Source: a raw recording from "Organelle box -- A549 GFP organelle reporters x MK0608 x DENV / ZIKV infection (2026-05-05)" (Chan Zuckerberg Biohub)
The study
Live A549 human lung adenocarcinoma cells carrying one GFP organelle marker and one mCherry virus reporter are filmed with or without dengue or Zika virus, in MK-0608 (a chemical inhibitor of viral genome replication) or its solvent DMSO.

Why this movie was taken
It is one of 16 fields of well B3, uninfected and given 30 µM MK-0608; uninfected DMSO fields (well B2) are the vehicle comparison. Four panels show one field: top left, GFP-SEC61B (endoplasmic reticulum marker); top right, label-free phase, one plane; bottom left, mCherry pAL40, a dengue infection sensor; bottom right, merge, GFP green and mCherry magenta. From general knowledge, such sensors are anchored in the endoplasmic reticulum and move into the nucleus once cut by viral protease; no virus was added here. Spinning-disk confocal, 0.353 µm per pixel. Only 4 frames, at 0, 6, 12 and 18 h after the first; drug timing is not given. Cells can move, divide or detach unseen between frames. GFP is a maximum projection that may not span the whole cell depth; gamma is 0.7, bright parts can saturate, and bleaching, drift and focus are uncorrected. Fields may overlap and are not independent replicates.

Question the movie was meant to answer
Without virus but with the drug, how do the cells, the endoplasmic reticulum marker and the sensor look over 18 h, and does anything change?

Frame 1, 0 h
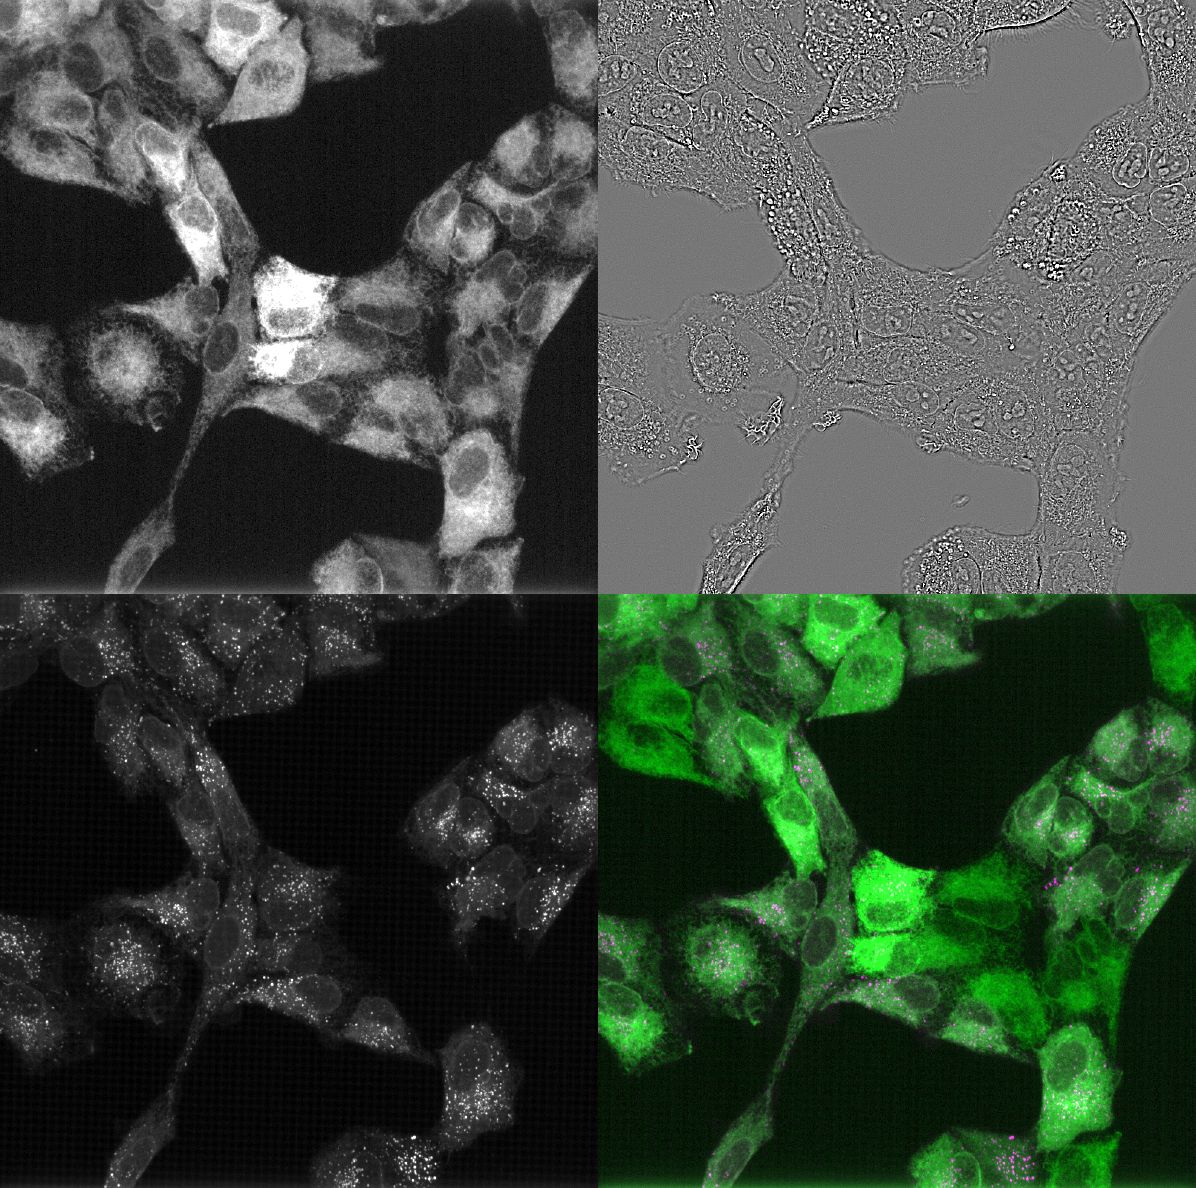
These A549 cells are uninfected, so MK-0608, a nucleoside analogue that stalls flavivirus RNA polymerase, has no viral target here; any change would have to come from the drug's effects on the host, from culture or from imaging. SEC61B belongs to the channel that passes new proteins into the endoplasmic reticulum (ER), the membrane system dengue and Zika remodel to replicate. The pAL40 sensor should stay tethered there unless viral protease cuts it and frees mCherry to enter nuclei.

At 0 h the cells look attached and viable, spread in interconnected islands with about a third of the field still bare, and phase shows intact nuclei with nucleoli. A long, thin process ties a spindle-shaped cell to the island above, perhaps a tether stretched as the cells moved apart. The ER is ordinary: dense around nuclei, continuous with the nuclear envelope and lacy toward thin edges. A few cells, mostly in the right-hand island, already have nuclei divided into SEC61B-rimmed lobes; vehicle fields have such nuclei at 0 h too. ER brightness differs greatly between neighbours, most likely from unequal transgene expression.

The sensor marks cytoplasm and faint envelope rims, but nuclei also hold a diffuse share, typically about three quarters of the puncta-free cytoplasmic level. With no virus present this is baseline, perhaps some untethered sensor or out-of-focus cytoplasm, and infection would have to be read as a rise above it. A neighbouring group of cells carries little or none, so it cannot report. Many cells also hold bright cytoplasmic puncta, possibly sensor accumulated in lysosomes, where mCherry stays fluorescent (PMC3931630), or aggregates; without virus, these cannot signify infection. Drug timing is unknown, so this may not be a pre-drug state.

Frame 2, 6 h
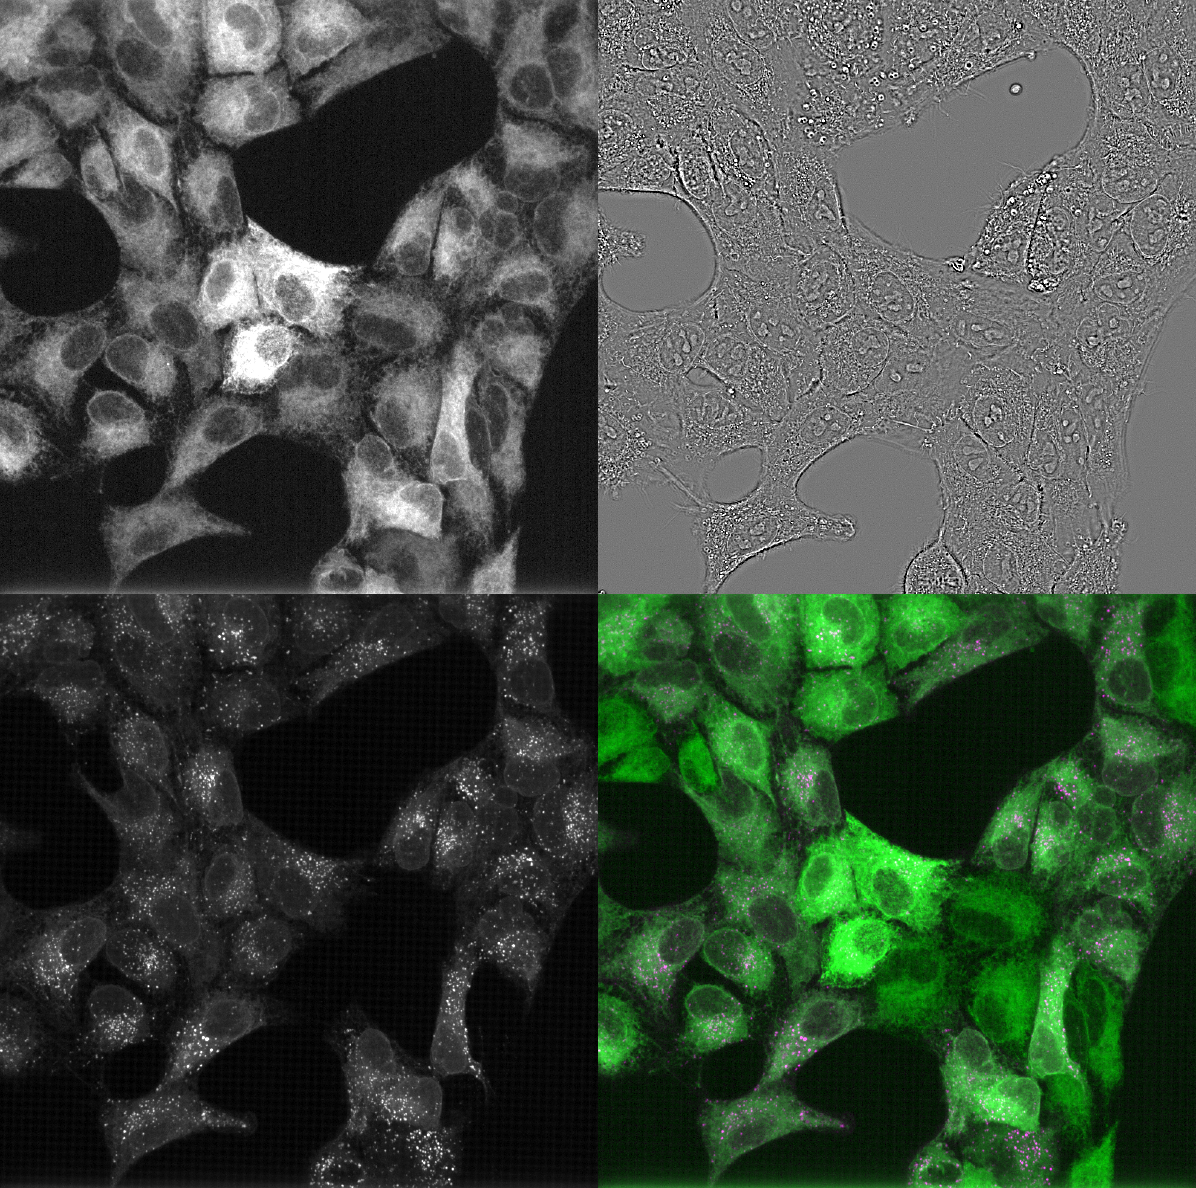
The cells have moved and spread, turning scattered islands into a more continuous sheet and cutting the bare ground from about 35% to 22% of the field. They now cover much of the open ground on the left and centre and enclose the remaining gaps, whose smooth concave margins probably reflect cortical actomyosin tension between attachment points. Near the long process seen at 0 h, a broad cell now has only a short tapered extension, consistent with retraction and respreading, though six unseen hours make its identity uncertain.

The culture is probably also dividing. At the lower edge a cell has rounded up, with ER and sensor puncta ringing an oval zone that lacks the usual diffuse sensor signal, as expected where a spindle and chromosomes displace membranes; a rounded cell in a vehicle field looks similar. The field edge cuts it, so mitosis is likely rather than certain. Three very bright SEC61B cells sit together where two were, through division or arrival of one of the bright elongated cells that lay nearby.

Such motility argues against overt toxicity from MK-0608 so far, and three vehicle fields closed gaps no faster over these 6 h. The ER kept its nuclear rims and lacy periphery while the cells changed shape. In cells that carry it, the sensor keeps its baseline pattern, cytoplasm brighter than a diffuse nuclear share, with no rise that would suggest protease. The cytoplasmic puncta persist at similar density, so they are probably part of its baseline handling.

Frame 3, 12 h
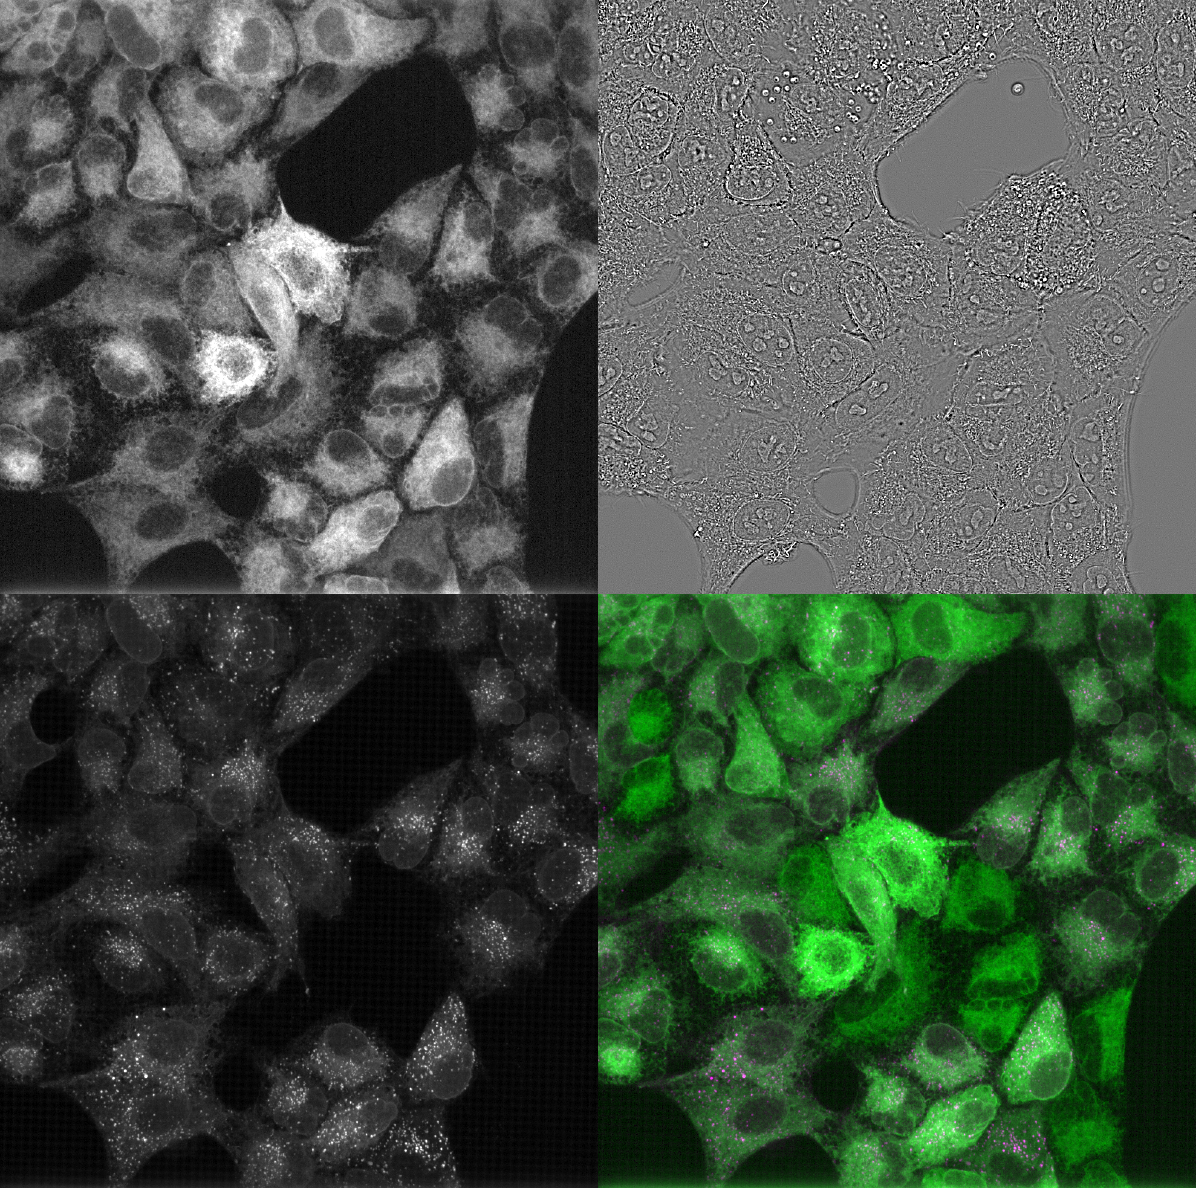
The sheet is still closing its gaps, and bare ground has fallen to about 12% of the field. Cells at the lower edge have spread across most of the lower opening, leaving a small round hole, while the left gap is down to a slit and the upper one has shrunk. Spreading and migration probably do most of this, with division adding cells. The pace over 6 h is similar to that in vehicle fields, so the drug is not visibly slowing it.

Right of centre, two adjacent, sensor-poor cells face each other with nuclei split into several SEC61B-rimmed lobes. They could be sisters from a recent division that re-formed nuclear envelope around missegregated or scattered chromosomes; ER-bounded vacuoles indenting the nuclei are an alternative. Other lobed nuclei sit along the upper right and at the upper left, and some were present from 0 h. Vehicle fields contain comparable, even more fragmented nuclei at 12 h, so the shape does not require MK-0608; whether the drug alters its frequency is not settled.

One of the very bright SEC61B cells now appears to be a narrow spindle squeezed between neighbours, its ER following its shape. The sensor shows no rise in its diffuse nuclear share, and its puncta persist.

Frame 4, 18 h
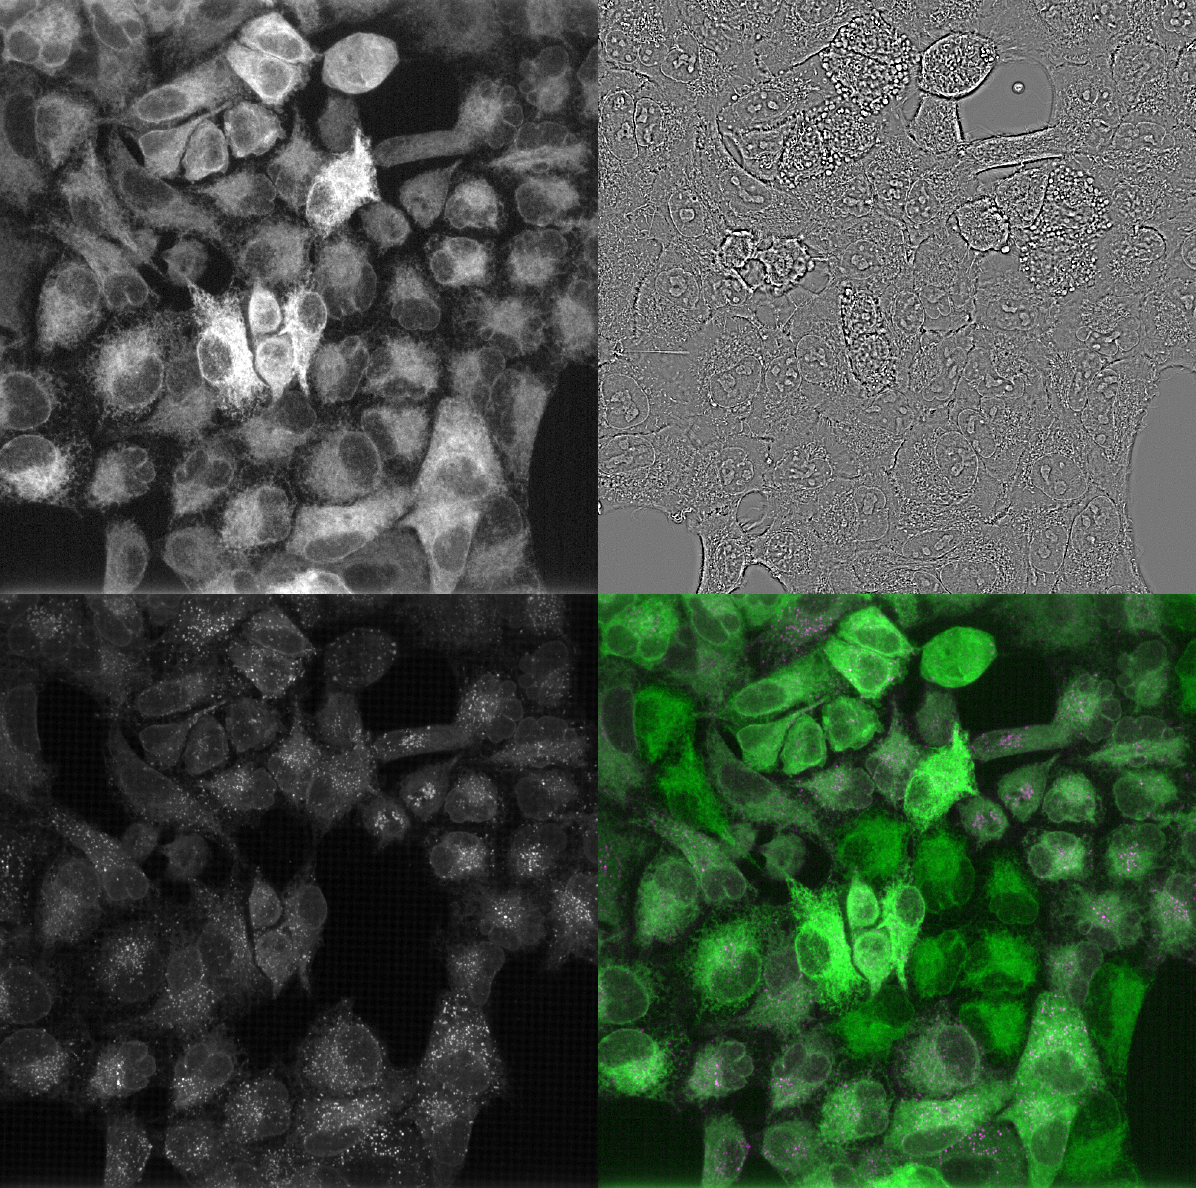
The culture is still filling in and probably proliferating, with only about 6% of the field now bare. The left slit has closed and the upper gap has shrunk greatly; near the lower edge an opening about 10 µm wide remains, thus the sheet is not fully sealed there. Among the very bright SEC61B cells, three have become five, with two small neighbours where the spindle-shaped cell lay. The sensor-poor patch also seems to hold more cells, so division is likely, though migration could contribute.

At the upper gap, a cell has rounded up with smooth ER and no clear nuclear outline; it may be entering mitosis or losing attachment. Left of centre, blebbed, refractile bodies over small, dim cells suggest local cell death. Several other cells are compact and strongly granular in phase, from vesicles, lipid droplets or stress, but most cells remain spread. Vehicle fields also contain rounded, refractile cells and vesicle-packed cells, so neither feature is peculiar to the drug.

Lobed, SEC61B-rimmed nuclei are now common, including in sensor-bearing cells. In several, the lobed region shows nucleoli and the lobes carry the same diffuse sensor signal as ordinary nuclei, which favours true nuclear lobes over vacuoles there. They occur in vehicle fields too; whether MK-0608 makes them or scattered death more frequent needs counts over many fields. The sensor's puncta cluster more tightly in some compact cells. Its diffuse nuclear share stays in the baseline range, reaching the cytoplasmic level in a few compact cells, where overlying cytoplasm may contribute; nothing here points to viral protease.

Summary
Uninfected A549 cells crawl, spread and probably divide, while SEC61B reports their ER and pAL40 tests for viral protease. MK-0608 has no viral polymerase to block here. At 0 h the cells formed islands around open ground; bare area then fell from about 35% of the field to 22% at 6 h, 12% at 12 h and 6% at 18 h. The left gap narrowed to a slit by 12 h and closed by 18 h, while the upper gap shrank. Openings at the lower left and right, and a small one near the lower edge, remained. Very bright SEC61B cells in the central group went from two at 0 h to three and then five at 18 h, suggesting division, and a rounded cell at the lower edge at 6 h was probably in mitosis. The ER kept nuclear rims and lacy edges throughout. Lobed nuclei were present from 0 h and became more evident by 12–18 h. At 18 h one cell had rounded, local blebbing suggested death, and compact, granular cells were more prominent. The sensor kept one pattern: bright cytoplasmic puncta, and a diffuse signal usually stronger in cytoplasm but also present in nuclei from the start.

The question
Largely answered for this field. All four frames show a mostly attached, viable culture with ordinary ER organisation. In sensor-bearing cells the nuclear share of diffuse signal, typically 0.65–0.8 of puncta-free cytoplasm, shows no sustained rise, as expected without protease. This nuclear baseline means infection cannot be scored from the mere presence of nuclear signal. Sensor-poor cells cannot report. What changes is the culture: gaps fill, lobed nuclei become more evident, and rounding and probable death appear at 18 h. Three vehicle fields behave similarly: their gaps close at a similar or slightly slower pace, and they contain lobed nuclei, rounded refractile cells, vesicle-filled cells and sensor puncta. No obvious drug effect is therefore seen, but a modest one cannot be excluded: fields within a well are not independent, there is one well per condition, and drug timing is unknown. Crowding, A549 variability or imaging stress could explain the changes. Uncorrected bleaching and focus prevent firm conclusions about ER or sensor amount.

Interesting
1. Lobed, SEC61B-rimmed nuclei exist at 0 h and become more evident by 18 h, and vehicle fields have them too. Nucleoli and diffuse sensor in the lobes favour true nuclear lobes in several cells, perhaps from faulty chromosome segregation, though vacuoles may indent others. The appearance is clear; the increase is moderately sure and its cause unknown. Test: a DNA dye with lamin staining, filmed every few minutes in drug and DMSO, with blinded counts.

2. Vesicle-filled cells beside the upper gap are visible from 0 h and more prominent by 18 h; similar cells occur without drug. They could hold lipid droplets, swollen lysosomes or lamellar-body-like organelles, since A549 cells form multilamellar bodies in long culture (PMC5085087). Their presence is sure; identity and spread between cells are guesses. Test: neutral-lipid and lysosome dyes, with tracking and a drug dose series.

3. Sensor-poor cells form a contiguous central patch from 0 to 18 h. They may be a clone that lost or silenced the sensor, creating local blind spots in infection scoring. Moderately sure of the patch, unsure of ancestry. Test: lineage tracking, then sorting, reporter sequencing and infection of the sorted cells.

